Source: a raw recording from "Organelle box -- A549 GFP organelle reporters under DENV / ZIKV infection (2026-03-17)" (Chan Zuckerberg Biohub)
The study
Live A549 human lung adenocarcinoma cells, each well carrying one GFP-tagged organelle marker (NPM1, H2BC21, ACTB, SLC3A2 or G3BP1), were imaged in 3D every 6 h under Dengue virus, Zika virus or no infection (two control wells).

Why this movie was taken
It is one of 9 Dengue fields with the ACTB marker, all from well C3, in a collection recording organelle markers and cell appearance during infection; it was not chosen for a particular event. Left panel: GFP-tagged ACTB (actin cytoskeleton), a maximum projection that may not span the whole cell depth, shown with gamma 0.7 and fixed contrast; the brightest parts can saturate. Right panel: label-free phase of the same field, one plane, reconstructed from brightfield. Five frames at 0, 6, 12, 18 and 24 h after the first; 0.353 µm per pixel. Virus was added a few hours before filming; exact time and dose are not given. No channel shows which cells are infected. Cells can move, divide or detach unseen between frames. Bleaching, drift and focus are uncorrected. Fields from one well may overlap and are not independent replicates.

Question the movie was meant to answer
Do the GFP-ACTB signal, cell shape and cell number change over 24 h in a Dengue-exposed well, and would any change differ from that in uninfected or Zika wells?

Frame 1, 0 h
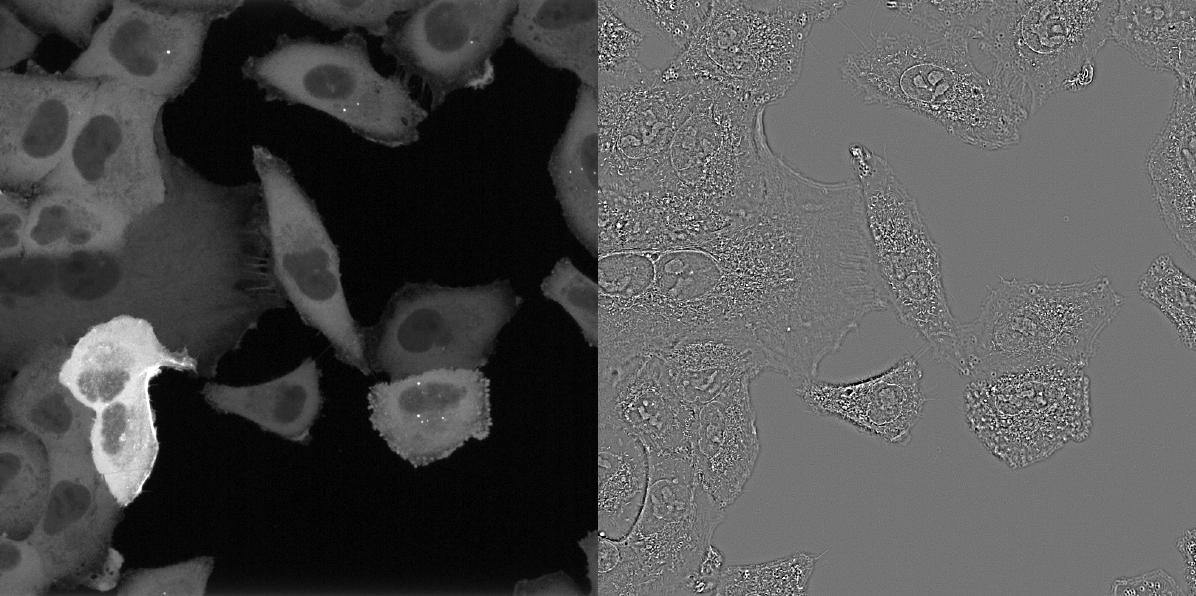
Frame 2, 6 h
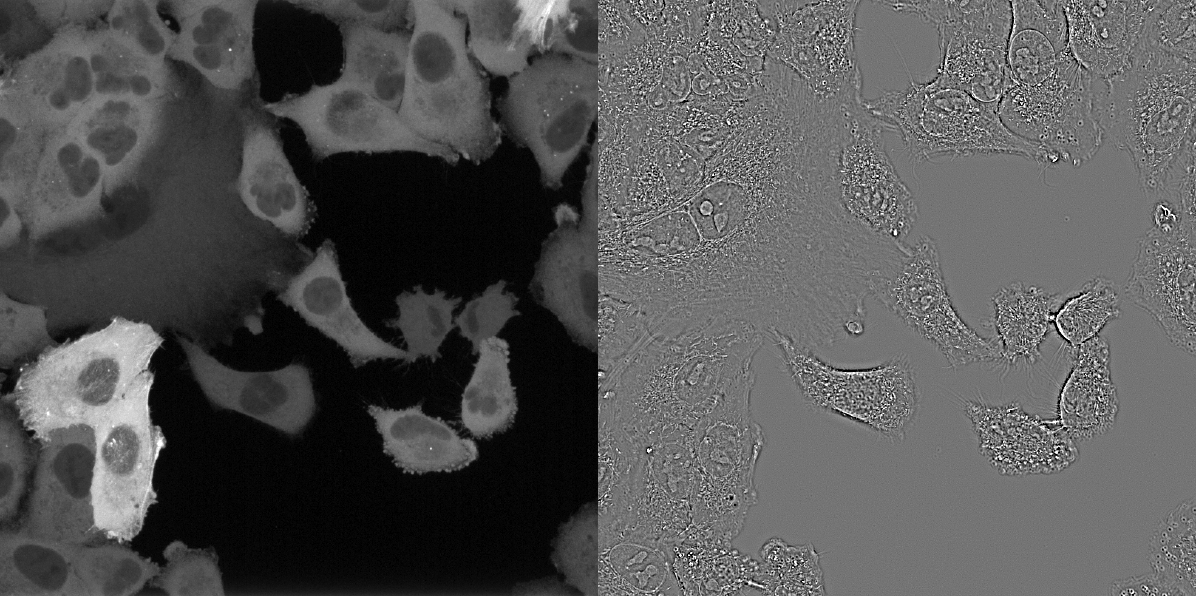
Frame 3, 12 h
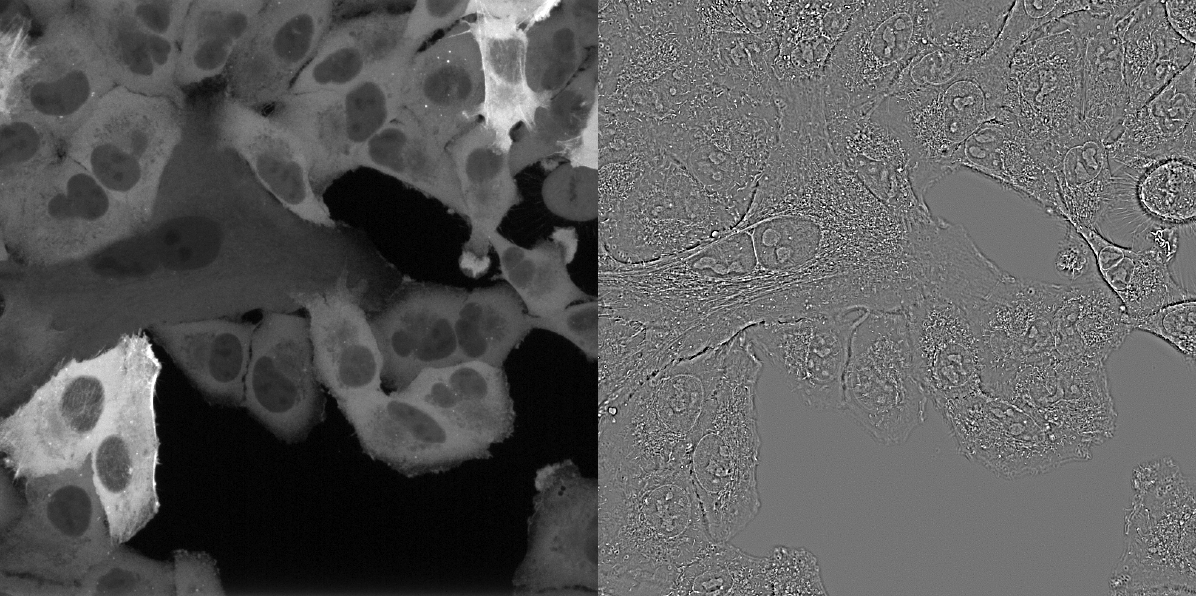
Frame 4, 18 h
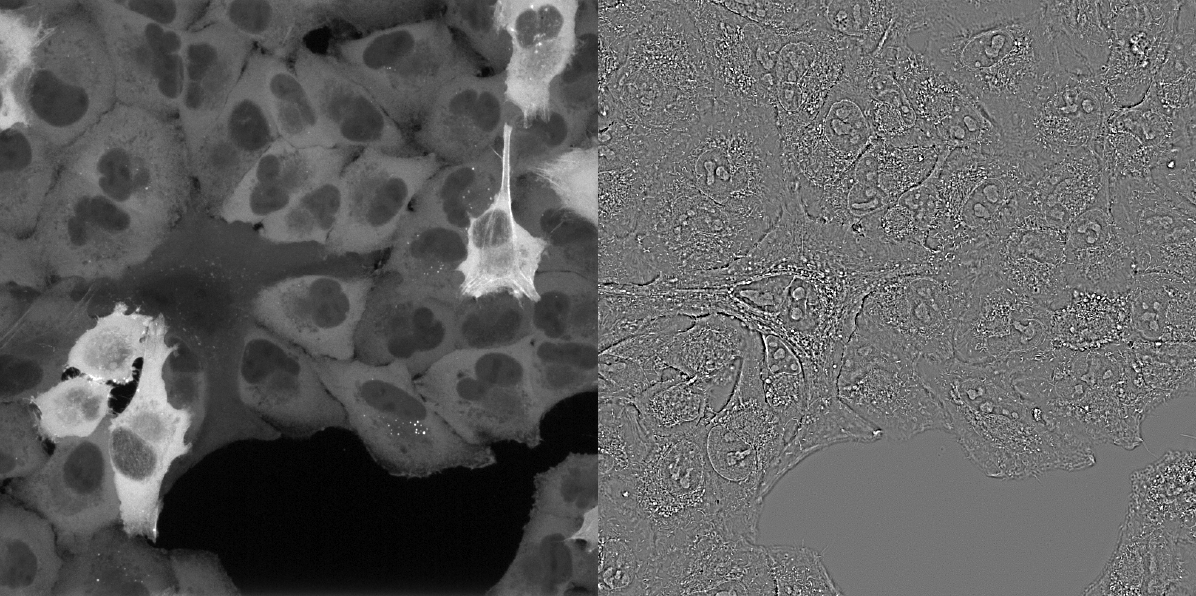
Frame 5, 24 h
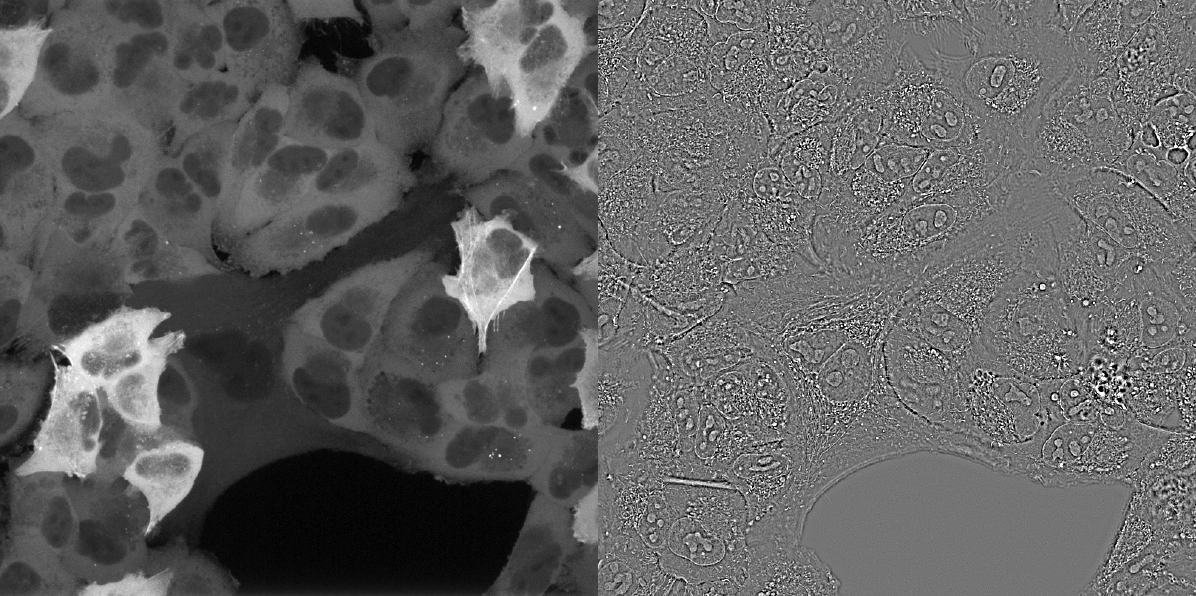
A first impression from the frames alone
A stable, filament-rich, high-ACTB state that looks inherited and coupled to contractility. Frames: a small minority of cells is far brighter in GFP-ACTB than its neighbours with few intermediates. These cells stay bright for 24 h, sit in small groups, and show thick bundles, spikes, straight edges or tails, whereas ordinary cells show mostly haze. Established: ACTB is a target of MRTF/SRF, which is activated when monomeric actin is depleted by polymerization. Inference: the bright cells could hold a self-sustaining high-SRF, high-filament state rather than simply carrying more tagged copies. Bright cells also occur without infection, so Dengue is not needed. Brightness alone makes filaments easier to see, which is the main confounder.

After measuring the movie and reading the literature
Bright tagged-actin cells mostly stay bright
A minority of lung cancer cells carry about three to five times more glowing actin than their neighbours and mostly stay bright from one 6-hour frame to the next, but fibre-rich texture goes with brightness only loosely, so uneven expression of the tag is a simpler explanation than an inherited contractile state.

The tests that would decide mechanism (tagged copy number, total ACTB, phalloidin, MRTF location) cannot be run on these movies, and the test of the claimed brightness-filament link came out mixed. That comes first because the reader's central idea depends on both.

What is seen: in this Dengue-exposed field a minority of A549 cells is far brighter in GFP-ACTB, 3.4-4.9 times the dim median over 6-12% of cell area. Saturation is too rare here to create it. Away from the border, bright objects had a bright object at or near the same place 6 h later in 23 of 26 object-intervals across six movies, counting the same cells repeatedly. The three losses were all near-threshold objects in one Dengue field; four of 30 later bright objects had no bright predecessor nearby, one of them very bright. Both uninfected fields have the class, so Dengue is not needed. Intermediates are common outside this movie.

What is inferred: inheritance. Two groups look like bright cells dividing into bright daughters, two cells becoming four here and one becoming two in an uninfected well. No such division was filmed.

Filaments: after dimming bright cells to ordinary level and restoring noise, over-nucleus texture in main stayed higher, 0.079 against 0.051, so visibility is not the whole story there. None of four other movies was significant alone; pooled, 0.074 against 0.055, nominal p=0.04, with repeated cells and a small upward bias. Ridge measures mostly lean toward bright cells but not in one uninfected field, alignment was not higher in either uninfected field, and edge contrast reversed in two of five movies. Cells of ordinary to slightly raised level in one uninfected field show obvious bundles, though my number does not separate them from plain neighbours. Maximum projection and compression could affect texture, not the basic brightness gap.

The best account, about 75%, is uneven tagged-actin expression kept in lineages. The nearest paper opened, PMC4274012, shows reporter levels passed to daughters through stable mRNA and protein, without a dedicated feedback. Two tagged alleles give about twice one (PMC12346671), so more than allele dosage is needed here. Tagged actin can itself stiffen cells (PMC4769141). A self-sustaining SRF state is not excluded but has no direct support, about 7%. The record names no tagging method or clonality. What remains new is a loose association between tag level and bundles, which is modest.

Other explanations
1) Self-sustaining high-SRF/MRTF, high-filament state: ~7%. For: ACTB is a known MRTF/SRF target (established knowledge); noise-matched texture excess in main and same direction in other movies. Against: 0 of 4 other movies significant alone; edge contrast reversed in 2 of 5 and equal in 1; alignment not higher in either uninfected field. Untested: SRF, MRTF, total actin, phalloidin, force.
2) Tagged-actin load makes more filaments or stiffness: ~10% as main driver of the texture difference; may coexist. For: actin-GFP raised cell modulus and reduced blebbing (PMC4769141). No untagged comparison here.
3) Pure visibility as the full account of texture: ~5%. Against: excess in main survives dimming plus noise. For: effect elsewhere is small and the method is biased slightly upward.
4) Thickness or shape: ~2%. Spread bright cells still read about 500-600.
5) Dengue effect: <1%; both uninfected fields show the bright cells.

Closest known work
Nearest: PMC4274012 (opened by passages): in reporter clones, high expressers give high lineages and low give low, depending on mRNA/protein stability. Same: a brightness level kept through lineages. Differs: not actin, no filament readout. What is left as new is only a loose, uncontrolled association between GFP-ACTB level and visible bundles.
PMC12346671 (opened by passages): GFP knock-in pools; biallelic about 2x monoallelic; random integration is a contaminant. Differs: TSPAN8, other cells.
PMC4769141 (opened by passages): actin-GFP raises modulus, reduces blebs, shows cytoplasmic haze. Differs: transient transfection, mesenchymal stem cells.
PMC4963197, PMC7910472 (not opened, abstracts): MRTF/SRF control by actin; neither abstract describes a heritable high-actin state.
PMC11037917 (not opened): split-mNeonGreen tagging, background.

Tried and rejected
Saturation or gamma as cause of the bright class in main: rejected. Pure visibility as full explanation in main: disfavoured, with a small known bias. Universal filament coupling: not supported. Total protein doubling in main: not shown; the left group's projected total was 9.8, 9.5, 9.0, 10.5e6 over 6-24 h, whereas uninfected2_3 rose 3.2 to 7.4e6 with saturation early and the border late. Nuclear share: nucleus/cytoplasm ~0.35-0.45 in bright and ~0.5-0.56 in dim cells, so not free GFP filling bright nuclei. First ridge script failed and was rerun. Projection, averaging, excerpting: max projection can merge filaments above and below the nucleus, favours bright thin features and may miss depth, so it could shift the texture measures and totals; 8-bit compressed, resized display limits fine texture; neither plausibly makes a 3-5x bright class at fixed contrast. Nuclei were hand-picked, unblinded, with repeated readings of the same cells.

